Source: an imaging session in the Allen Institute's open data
# When the eye jumps, V1 treats an old picture as new

The mouse in this session had a habit. It ran, spotted a change in a flashing picture, stopped to drink its reward and, as it finished, flicked its eye sideways. The next flash showed the same picture as before, yet primary visual cortex answered as strongly as it does to a real change, and largely with different cells. The next visual area up kept more of its usual pattern.

The habit exposes what "new" means to this circuit. The enlarged response that marks a change seems to come from any input that reaches rested cells, whether the world moved or the eye did. The same hour also shows how long cells take to recover, and how loosely the size of their response is tied to what the animal does.

## The circuit and the experiment

Primary visual cortex (V1) holds a map of the retina in which each excitatory neuron responds to features in a small patch of the scene. The neighbouring lateromedial area (LM) receives much of its input from V1. Neurons in both adapt, responding less to input they have just received. Earlier work on this task proposed that adaptation is itself the memory that lets a mouse notice a change (Hu and colleagues, 2021, PLoS Computational Biology).

A head-fixed male mouse on a running disc watched a natural picture flash for a quarter of a second every three quarters of a second. Licking when the picture changed earned water, and licking too early postponed the change. The mouse knew the task, but this was its first day with these eight pictures. Five minutes of grey screen came before and after the hour-long task, and five minutes of film closed the session.

The calcium indicator GCaMP6f reported the activity of 1,027 excitatory neurons, 694 in V1 and 333 in LM, after removal of 108 probable duplicates. Each area was imaged at four depths. "Upper" here means 73 to 281 µm, and "deep" means 355 to 371 µm, probably near the top of layer 5.

The standard results held. Sixty percent of cells distinguished among the pictures, most of them favouring just one. A repeated flash produced a detectable calcium event in 2.7% of cells, and a rewarded change in 6.0%. That sparse activity identified the picture on 98% of held-out flashes. Occasional omitted flashes drew no population response.

Below, response sizes are multiples of an ordinary repeat: the fifth or later repeat of the same picture while the mouse was running and working. On this scale a rewarded change measures 1.9, and the background activity during an omitted flash about 0.3. Bracketed ranges are 95% confidence intervals.

## 1. An eye movement gives V1 a false change

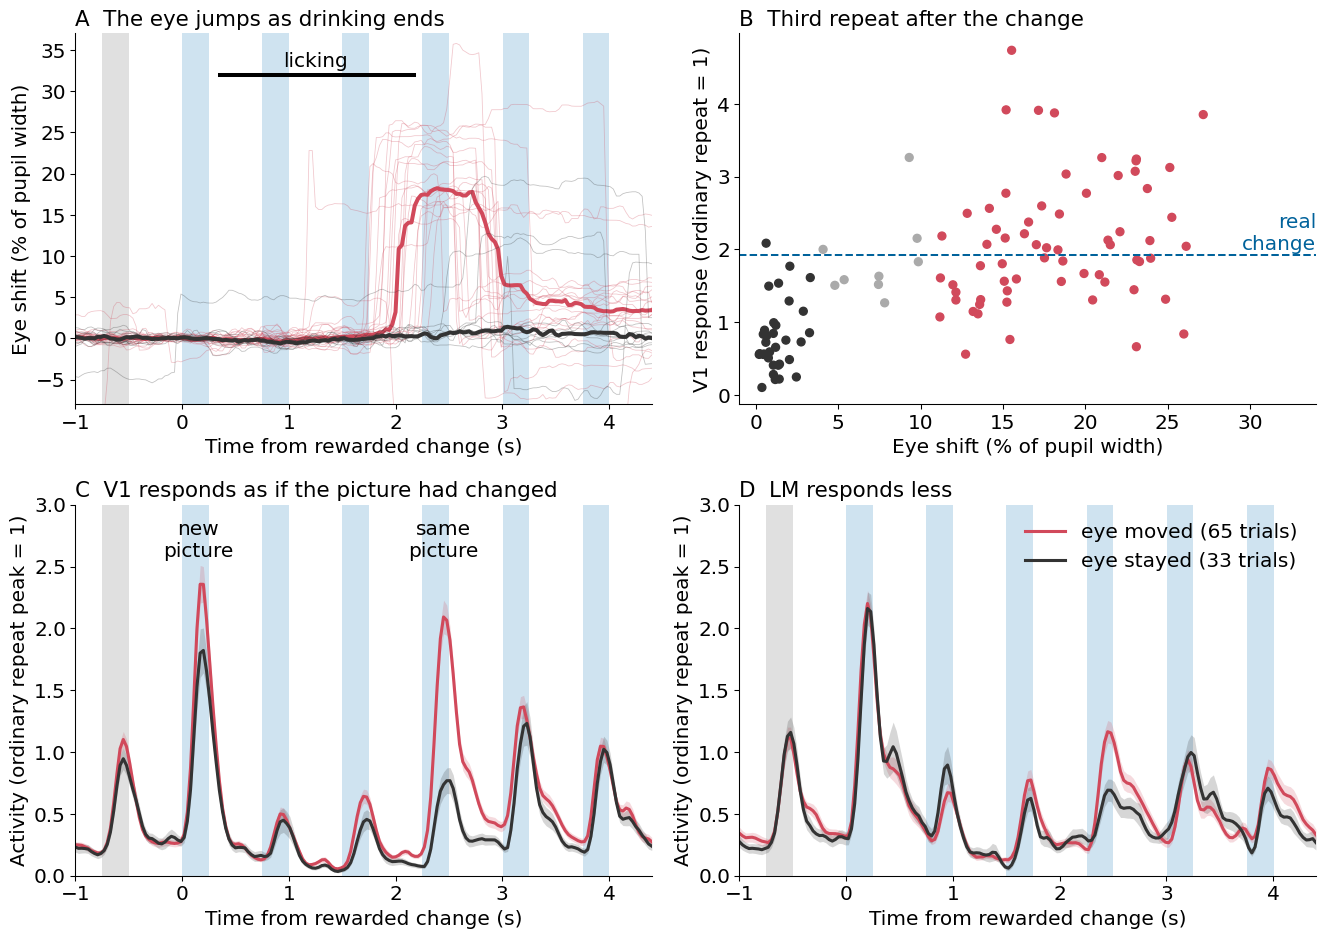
After a correct lick the mouse halted and drank, and V1 responses to the next two flashes fell to 0.53, about the level of a resting mouse. On 92 of 116 rewarded trials the eye then jumped, at a median of 2.1 s after the change, just as licking ended. The large jumps covered a median 18% of the pupil's width, nearly always in the same direction. This put the eye in a new position for about a second, just in time for the third repeat (blue bands mark flashes of the new picture).

On the 65 trials with a large jump, V1 answered that repeat with 2.11 (1.90–2.32). The real change on those trials had drawn 1.98. On the 33 trials where the eye had not moved by then, the repeat drew only 0.79 (0.64–0.97). LM responded to real changes just as strongly as V1, at 1.97, but to the displaced repeat with only 1.26.

The end of drinking does not explain this. Among flashes free of licks the contrast was still 2.18 against 0.96. The mouse was nearly stationary in both cases, and brain movement was similar. On six trials where the jump came too late for the third repeat, the large response moved to the fourth. On four trials where the eye jumped but the flash was omitted, V1 stayed quiet. Jumps away from the usual gaze also worked while the mouse ran between rewards (1.83, 22 flashes), although jumps back to it gave only 1.3.

LM was not always spared. Late in the session, when the mouse sat still, large jumps roughly doubled the response in both areas, from 0.54 to 1.23 in V1 and from 0.61 to 1.34 in LM (29 flashes).

V1 is known to receive a non-visual signal about eye movements from the thalamus (Miura and Scanziani, 2022, Nature). Something like it may contribute here, since jumps on the grey screen raised V1 activity by about 0.2 on the same scale. Arousal may add a little, because jump trials began with slightly larger change responses. But most of the burst needed a picture, and the likely cause is that the picture landed on unadapted parts of the retinal map.

The mouse showed no sign of being fooled. Away from rewards it licked to 3 of 25 repeats that followed a gaze shift, against 13% of repeats with steady gaze. The sample is small, but it suggests that the decision uses more than total V1 activity.

## 2. V1 swaps its cells, while LM keeps more of them

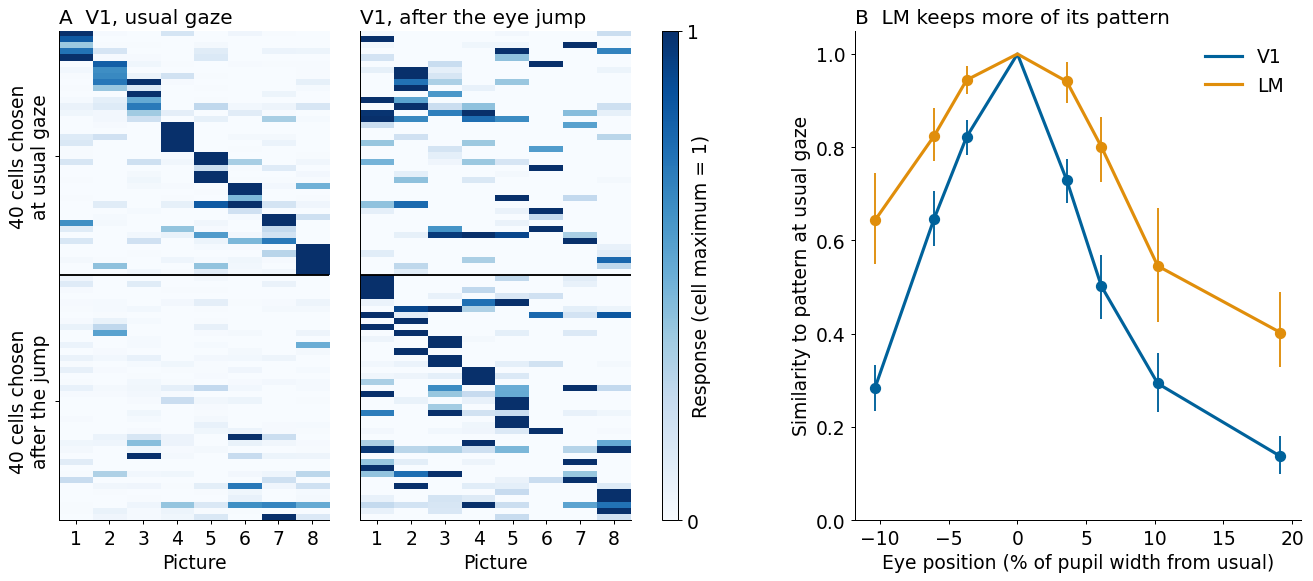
The burst was carried mainly by newcomers. For any picture, the tenth of V1 cells that usually responded best supplied about three quarters of the activity on an ordinary repeat. After the jump they supplied 37%, against 65% on rewarded trials without a jump. In the left panels, which show trials not used to choose the cells, the usual responders lose their orderly preferences and previously quiet cells take over.

The newcomers were visual and selective. The 354 V1 cells that ranked in no picture's top tenth at the usual gaze identified the picture on 95% of held-out flashes after a jump. A general motor or arousal signal could not do that. Such cells also identified about three quarters of real changes, so some had probably just been adapted. Others may have been waiting for the right part of a picture to fall in the right place.

On a similarity scale where 1 means that cells keep the same picture preferences, allowing for trial noise, V1 retained 0.18 (0.14–0.23) after the jump and LM retained 0.46 (0.37–0.56). Without a jump the values were 0.80 and 0.98. Similarity fell steadily with gaze displacement in either direction, and always faster in V1 (right panel). LM was the more tolerant area at the three upper depths, while deep cells retained about 0.5 in both areas. The difference between areas appeared again late in the session, when the mouse sat still and earned nothing: 0.38 in V1 against 0.73 in LM.

The most fragile pattern, at 0.07, lay 261 µm down in V1, near the layer that receives thalamic input. Even so, V1 did not lose everything. Its usual patterns still identified 63% of the displaced pictures, where chance is about one in eight.

Receptive fields generally grow along the mouse's visual hierarchy (D'Souza and colleagues, 2022, Nature Communications). An LM cell that pools over more space would keep seeing its feature after a small shift, and would stay adapted to it. That would explain LM's steadier pattern and its smaller burst after rewards, though not its full-sized burst at rest. Receptive fields were not mapped here, so the two sites might also have been viewing different parts of the pictures.

## 3. A picture leaves a trace for tens of seconds

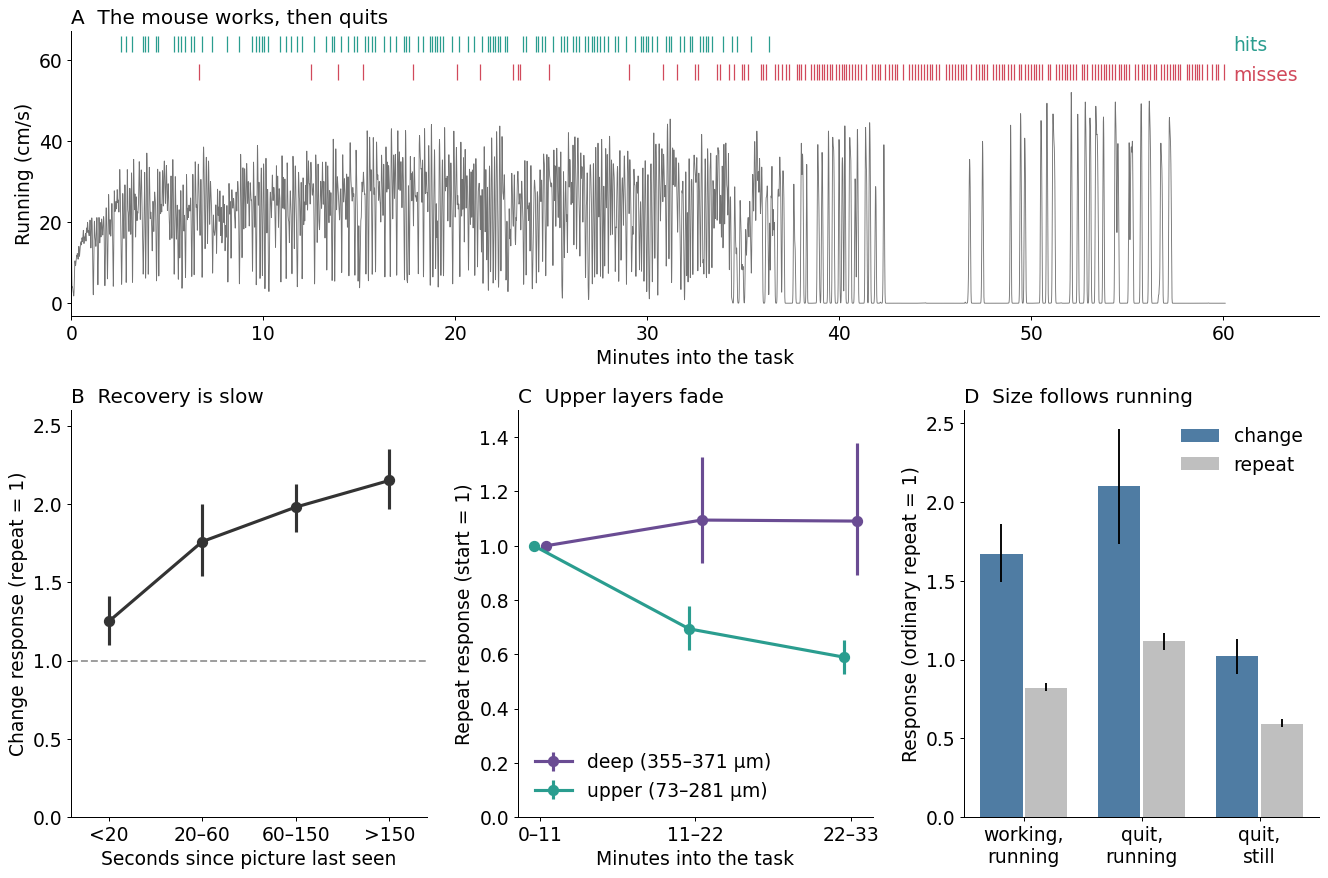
The task only requires remembering a picture across half a second of grey, but the cortex stayed adapted far longer (panel B). In the running mouse, a change back to a picture seen within the last 20 s drew just 1.25. The response was 1.76 after an absence of 20 to 60 s, 1.98 after 60 to 150 s, and 2.15 after longer. Each doubling of the absence added about 0.16, allowing for picture identity, running, pupil size, gaze and time in the session. A single omitted flash gave only slight relief, raising the next response to 1.16.

The change response therefore reports how long a picture has been away, even when other pictures have filled the interval. A slowly recovering depression of the synapses that the picture drives would behave this way, as would slow adaptation within the cells.

The mouse's success did not follow this recovery. While working, it caught 13 of 15 quick returns and 24 of 27 longest-absent pictures, although the extra activity above a repeat differed about fourfold. Response size may still count for something, since the 16 changes it missed drew 1.45, against 1.95 for those it caught. But that gap halved after allowing for the picture, its absence and the mouse's state, and it appeared only in detected events, not in fluorescence.

## 4. Upper layers tire of the new pictures, and deep cells do not

A slower decline ran underneath (panel C). Between the first and third 11-minute stretches of the task, the repeat response of the 901 upper cells fell to 59% (53–65%) of its starting size. Five of the six upper planes faded clearly, with the shallowest LM plane the exception. The 126 deep cells held at 109% (89–137%). The evidence here comes from deep V1, at 103%, because deep LM cells were on average briefly suppressed by each flash and had little response to lose.

Drowsiness is an unlikely cause, because the mouse ran faster and its pupil widened over this period. With speed and gaze matched, the upper response still fell to 64%. Cells in those five planes whose resting brightness stayed constant faded too, which argues against a drifting focus. Responses in the tissue surrounding the cells faded at every depth, so the deep cells did not borrow their stability from it. They did brighten by about 2% relative to that tissue, and whether they truly strengthened is uncertain.

After days of training, familiar pictures drive upper-layer excitatory cells less than novel ones, and they also stop driving VIP interneurons, which release excitatory cells from inhibition (Garrett and colleagues, 2020, eLife). A reasonable guess is that this session caught the first half hour of that process, with deep cells depending less on the novelty boost.

The loss was not fixed, however. During late sprints, with a wider pupil and a different gaze, upper responses returned to 89% of their starting size. And with no familiar pictures for comparison, fading novelty cannot be separated from general habituation.

## 5. The cortex keeps signalling after the mouse quits

For 33 minutes the mouse ran almost continuously and caught 110 of 126 changes, with a median reaction time of 0.36 s. It also licked to about one repeat in ten. Then it gave up, presumably sated, and after minute 37 it caught none of 132 changes (panel A). It sat still for about four fifths of that time and sprinted in between. This separates running from working, though not from arousal, since the pupil widened during sprints.

Response size followed running (panel D). Changes drew 1.67 in the last stretch of work, 2.10 during sprints after quitting (24 changes), and 1.02 at rest (104 changes). Changes remained nearly twice as effective as repeats in all three states, and even at rest the cells identified 94% of repeated pictures. The change signal thus needs no intention to lick. It apparently still reached the legs: a sprinting mouse slowed by a median of 12 cm/s after a change, against 4 cm/s after a repeat.

Running also seemed to alter which cells responded, since V1's patterns during sprints and rest had a similarity of only 0.30. Gaze explains part of this, because the eye sat in different positions in the two states, 13% of a pupil width apart. Running during work and resting had a similarity of 0.52, which rose only to between 0.60 and 0.72 at matched gaze, while resting responses stayed about a third smaller. Running probably does at least two things here: it raises gain through arousal systems, and it moves the picture on the retina.

## 6. One picture was well represented and often ignored

While working, the mouse caught only 6 of 14 changes to one particular picture, against 104 of 112 for the other seven. Its successful licks to that picture were also slower, at 0.48 s against 0.36 s.

The recorded cells had no such difficulty. In absolute size this picture's change response was 12% above the average of the others, and the population identified it correctly on all eight misses. Its repeats were strong too, so the change stood out from them somewhat less, at 1.6 against 1.9. Yet the two pictures with the weakest change responses, about 60% as large, were caught on 28 of 31 occasions, and one of them reached only 1.25 times its own repeats.

Repeats of the neglected picture also drew the lowest rate of false licks, 2% against 11% for the rest. That looks like a bias against responding to the picture. One guess is that downstream circuits, trained on the old picture set, give little weight to the cells this new one excites. Cortex outside the imaged patches could also have responded differently.

## 7. The grey screen barely echoes the pictures

Without pictures, activity ran at 43% of its working level before the task, when the mouse was running, and 61% afterwards, when it mostly rested. Cells that preferred the same picture had almost no special tendency to fire together on grey. With shared arousal set aside, their mean correlation exceeded that of other pairs by at most about 0.002. In V1 a similarly tiny excess was already there before the mouse had ever seen the pictures. This is no sign of replay, although five minutes of sparse activity could hide a weak one. The cells that a picture recruits seem to be united mainly by their visual input.

Some cells favoured the short grey gaps within the task. Of the deep cells, 22% were reliably more active late in the gap than during the flash, against 4% of upper cells. They may respond to a picture's disappearance, or escape from the inhibition each flash recruits.

## 8. Three unusual LM cells

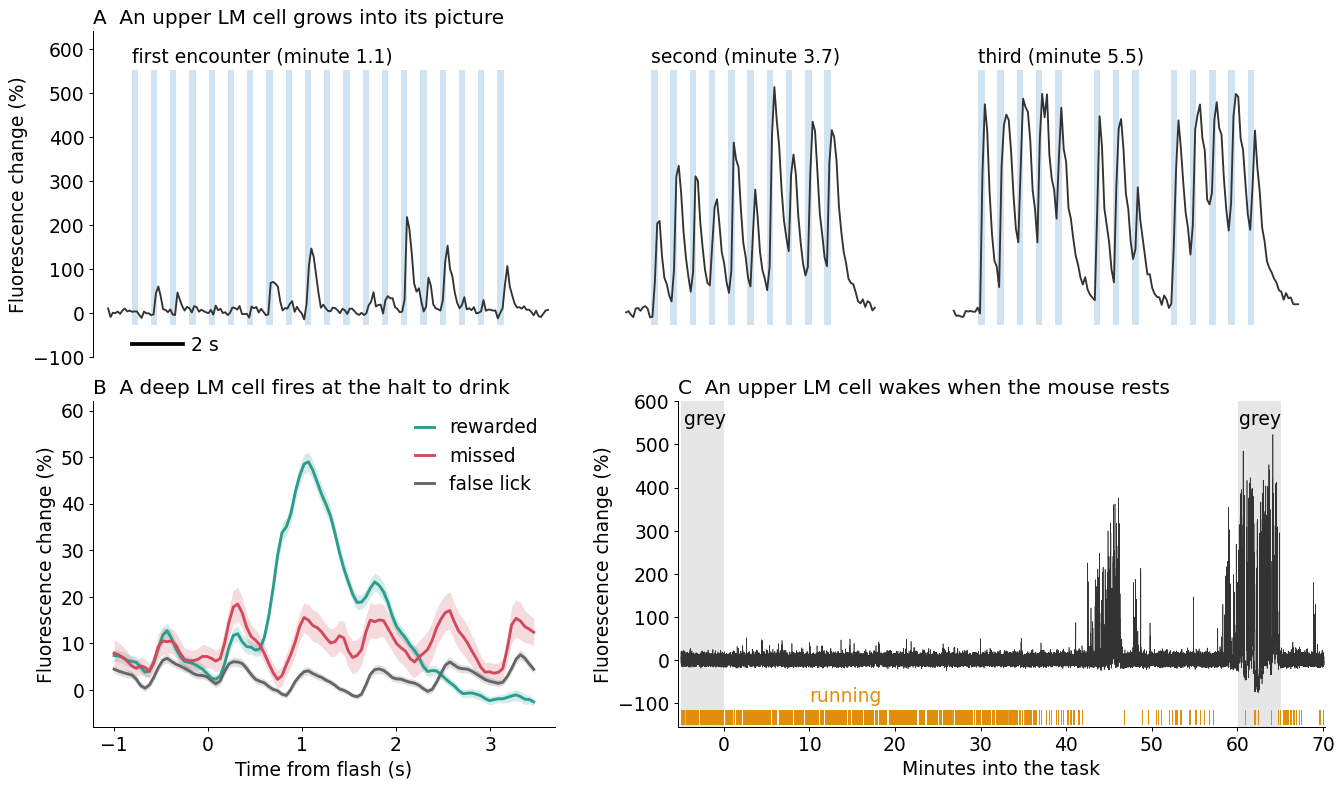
One cell at 83 µm went against the general fading (panel A). On first meeting its picture it responded weakly, to 8 of 20 flashes. By the third encounter, about four minutes later, its fluorescence response was seven times larger, while the rest of the population was responding less. After that first encounter it answered 457 of 478 flashes of this picture, over a wide range of gaze positions, and only 0.6% of other flashes. Its response shrank again later in the hour. Rapid strengthening of its inputs is a tempting explanation, but it rests on one cell.

A cell at 355 µm looked like a reward neuron (panel B). It fired during 94% of drinking bouts, when most of the circuit was subdued, and after only 22% of false licks. Yet it fired just as strongly when the mouse braked from late sprints with no water on offer. It more probably signals the end of a run.

A third cell, also at 83 µm, was nearly silent throughout the work and during the first grey screen, when the mouse was running (panel C). It came alive during long rests. On the final grey screen it alone produced 10% of all the activity detected in the 1,027 cells. Running and pictures both appear to hold it down, perhaps through inhibition.

## What this session suggests

These are correlations from one mouse, with one imaging site in each area, and calcium imaging misses many single spikes. Within those limits, the size of the cortical response reflected how recently an input had arrived, where it fell on the retina and whether the animal was running. It could be large for an unchanged picture, small for a change the mouse caught, and undiminished in a running mouse that no longer licked. Adaptation probably gives V1 a signal for new retinal input. Turning that into evidence that the world has changed takes further steps, and LM's steadier pattern across eye movements may be one of the first.

